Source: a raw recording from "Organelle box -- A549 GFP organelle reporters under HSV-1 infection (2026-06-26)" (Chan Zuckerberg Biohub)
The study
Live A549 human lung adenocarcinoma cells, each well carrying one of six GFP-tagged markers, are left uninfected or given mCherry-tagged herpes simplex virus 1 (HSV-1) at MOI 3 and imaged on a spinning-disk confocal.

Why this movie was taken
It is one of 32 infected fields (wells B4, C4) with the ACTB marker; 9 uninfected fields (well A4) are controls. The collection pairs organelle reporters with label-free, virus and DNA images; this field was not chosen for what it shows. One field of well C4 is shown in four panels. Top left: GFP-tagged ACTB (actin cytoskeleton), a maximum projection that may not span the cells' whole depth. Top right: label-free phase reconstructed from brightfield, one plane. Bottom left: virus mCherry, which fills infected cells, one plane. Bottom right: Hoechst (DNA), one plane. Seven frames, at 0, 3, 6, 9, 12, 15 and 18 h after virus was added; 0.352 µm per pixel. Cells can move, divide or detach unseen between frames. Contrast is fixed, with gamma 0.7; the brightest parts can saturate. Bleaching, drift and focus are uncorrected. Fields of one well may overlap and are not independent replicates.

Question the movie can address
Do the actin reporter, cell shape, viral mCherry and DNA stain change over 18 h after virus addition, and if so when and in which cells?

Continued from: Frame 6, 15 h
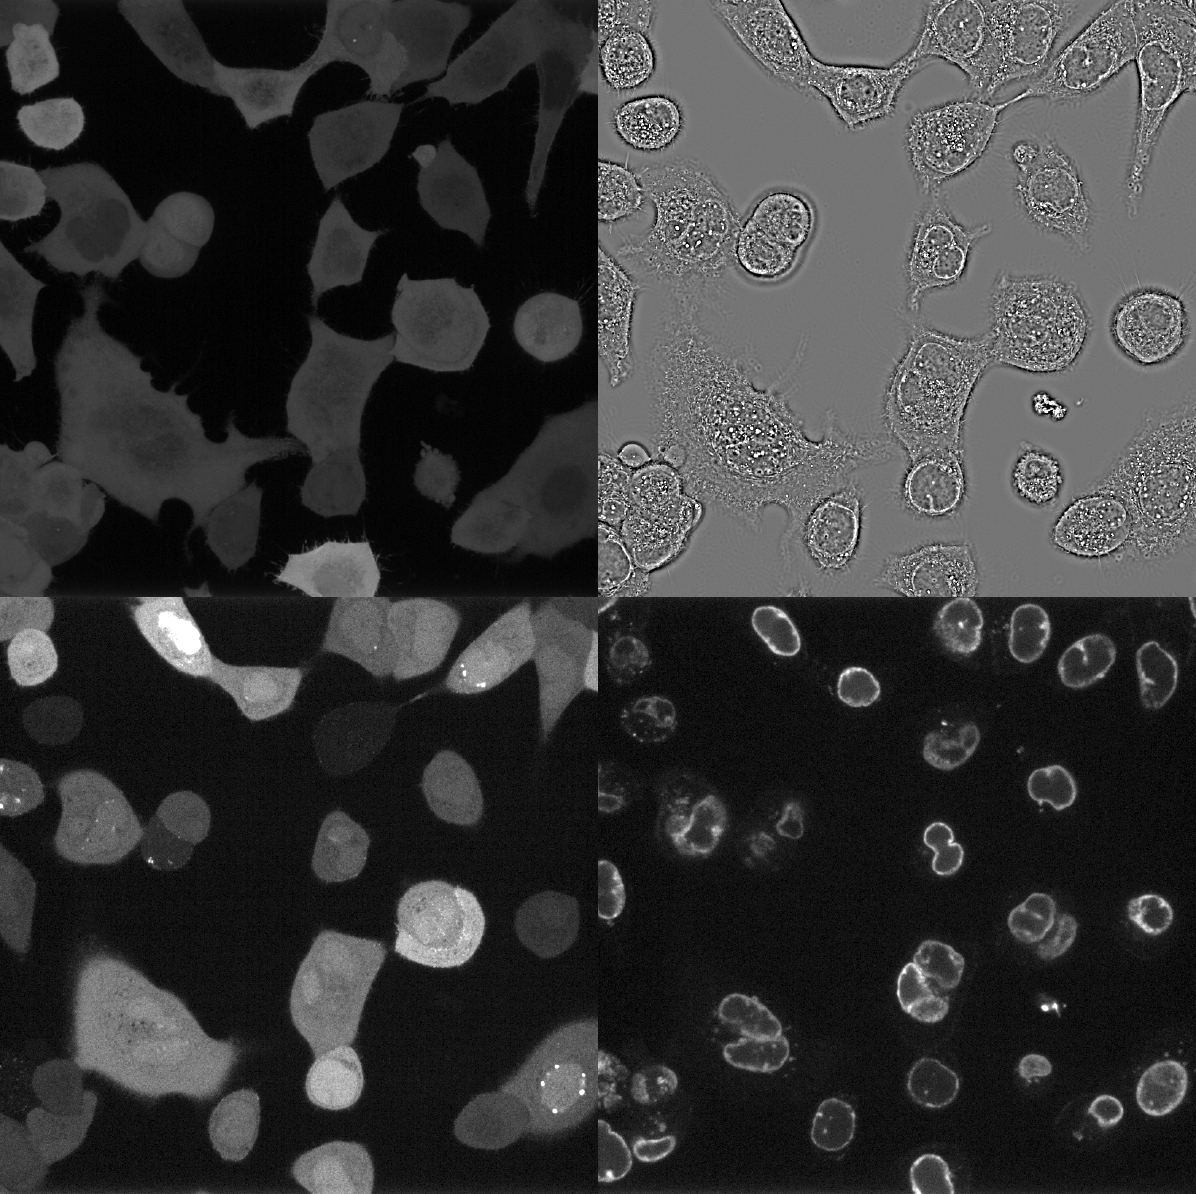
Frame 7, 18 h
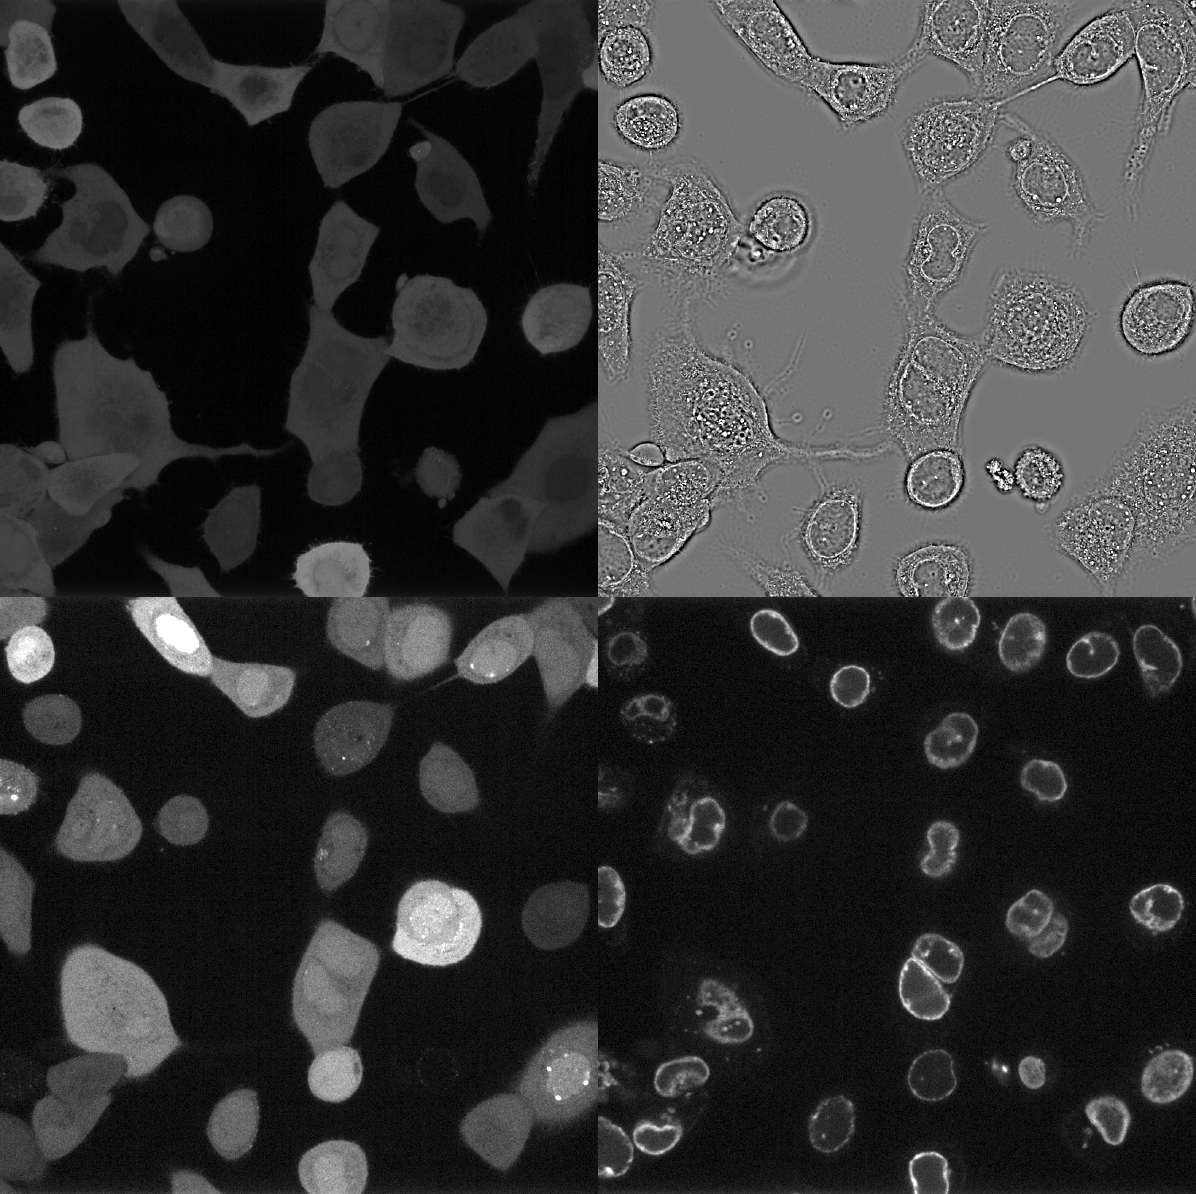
Infection is now nearly universal, and more cells are beginning to fail while others keep reshaping. The late-starting teardrop cell brightens in mCherry, gains puncta and shows a Hoechst-rimmed nucleus, completing a delayed version of its neighbours' sequence. The large positive cell withdraws its forked protrusion to a thin tether, leaving beaded retraction fibres, while its paired nuclear outlines become crumpled and fragmented. Their combined Hoechst area falls from about 510 to 300 µm² and their slight mCherry excess over the cytoplasm disappears, probably late nuclear damage, though one plane may exaggerate this.

In the rounded doublet, the dimmer, spotted cell is gone, with blebby debris beside the survivor, so it probably died or detached. Yet the cell cupped by the broad spread cell has flattened into an angular shape as its mCherry rose. The brightest ACTB cell has contracted again, so its 15 h spreading did not last.

The knobbly cell stays dark inside but gains a faint mCherry outline, perhaps virus or debris stuck to its surface. The bright cupped pair keeps its internal boundary, favouring engulfment or overlap over fusion.

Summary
HSV-1 delivers its genome to the nucleus, expresses viral genes there and builds replication compartments that displace host chromatin. At 0 h these A549 cells were mostly flat, with diffuse ACTB, textured nuclei and no mCherry. By 3 h many had contracted onto retraction fibres, while only one showed faint mCherry. By 6 h cell cover had fallen from about 60% to a third of the field, viral expression was detectable in a subset, and several nuclei had bright Hoechst rims or dark pockets, probably marking viral compartments. From 9 to 15 h mCherry rose in nuclei and cytoplasm of most cells while many contracted cells respread. Infected cells thus still remodelled actin and re-adhered. A teardrop cell lagged, turning mCherry-positive only at 15 h as its chromatin opened. One of a rounded pair dimmed and lost its rimmed nucleus at 15 h and had disappeared beside debris by 18 h, when nearly every cell was positive and the large cell's nuclei looked crumpled. One knobbly cell kept a compact nucleus and a dark interior.

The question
The movie answers most of this. All four readouts change, but not in one fixed order. Shape changes first, at 3 to 6 h, in cells with and without detectable mCherry, and partly reverses by 9 to 15 h. mCherry appears faintly at 3 h in one cell, in several by 6 h and in most by 9 to 12 h. Hoechst rims and pockets appear from 6 h, sometimes in cells with only trace mCherry, and dominate by 12 h. ACTB redistributes with shape and shows transient puncta, but no consistent actin rearrangement; its median brightness over cells falls by about a quarter in two infected fields, against about 15% in two uninfected ones. Those uninfected fields show no mCherry, almost no hollow nuclei and continuing mitoses, and their cell cover rises from 42-47% to about 80-90%. A second infected field of this well contracts on the same schedule. The contraction therefore goes with infected wells, but viral action and other inoculum effects cannot be separated.

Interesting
1. Contraction was often reversible during infection and absent from uninfected fields. It could reflect entry, early viral expression or something else in the inoculum. I am confident of the respreading, but not of its cause. UV-inactivated virus, virus-free inoculum and imaging every few minutes would separate these.

2. The rounded cell cupped by its neighbour was barely labelled at 9 h and nearly as bright by 15 h, with a boundary still visible at 18 h. The two already lay side by side at 0 h. This could be a cell-in-cell structure with delayed infection, or simple overlap; engulfment is only moderately likely. Membrane-labelled z-stacks and mixed differently coloured cells would test it, and would also reveal fusion.

3. Hoechst dots lay outside nuclei at 0 h, notably in the large cell and the knobbly pair, and similar dots occur in uninfected fields, so infection does not create them. They might be mitochondrial DNA, dye in lysosomes or mycoplasma. Mitochondrial and lysosomal co-staining plus mycoplasma PCR would distinguish these. HSV-1 is reported to trigger massive breakdown of mitochondrial DNA through UL12.5 [PMC8609356], yet dots persist at 18 h in the knobbly pair, one cell of which was positive from 9 h. Either these dots are not mitochondrial DNA or its loss is incomplete there.

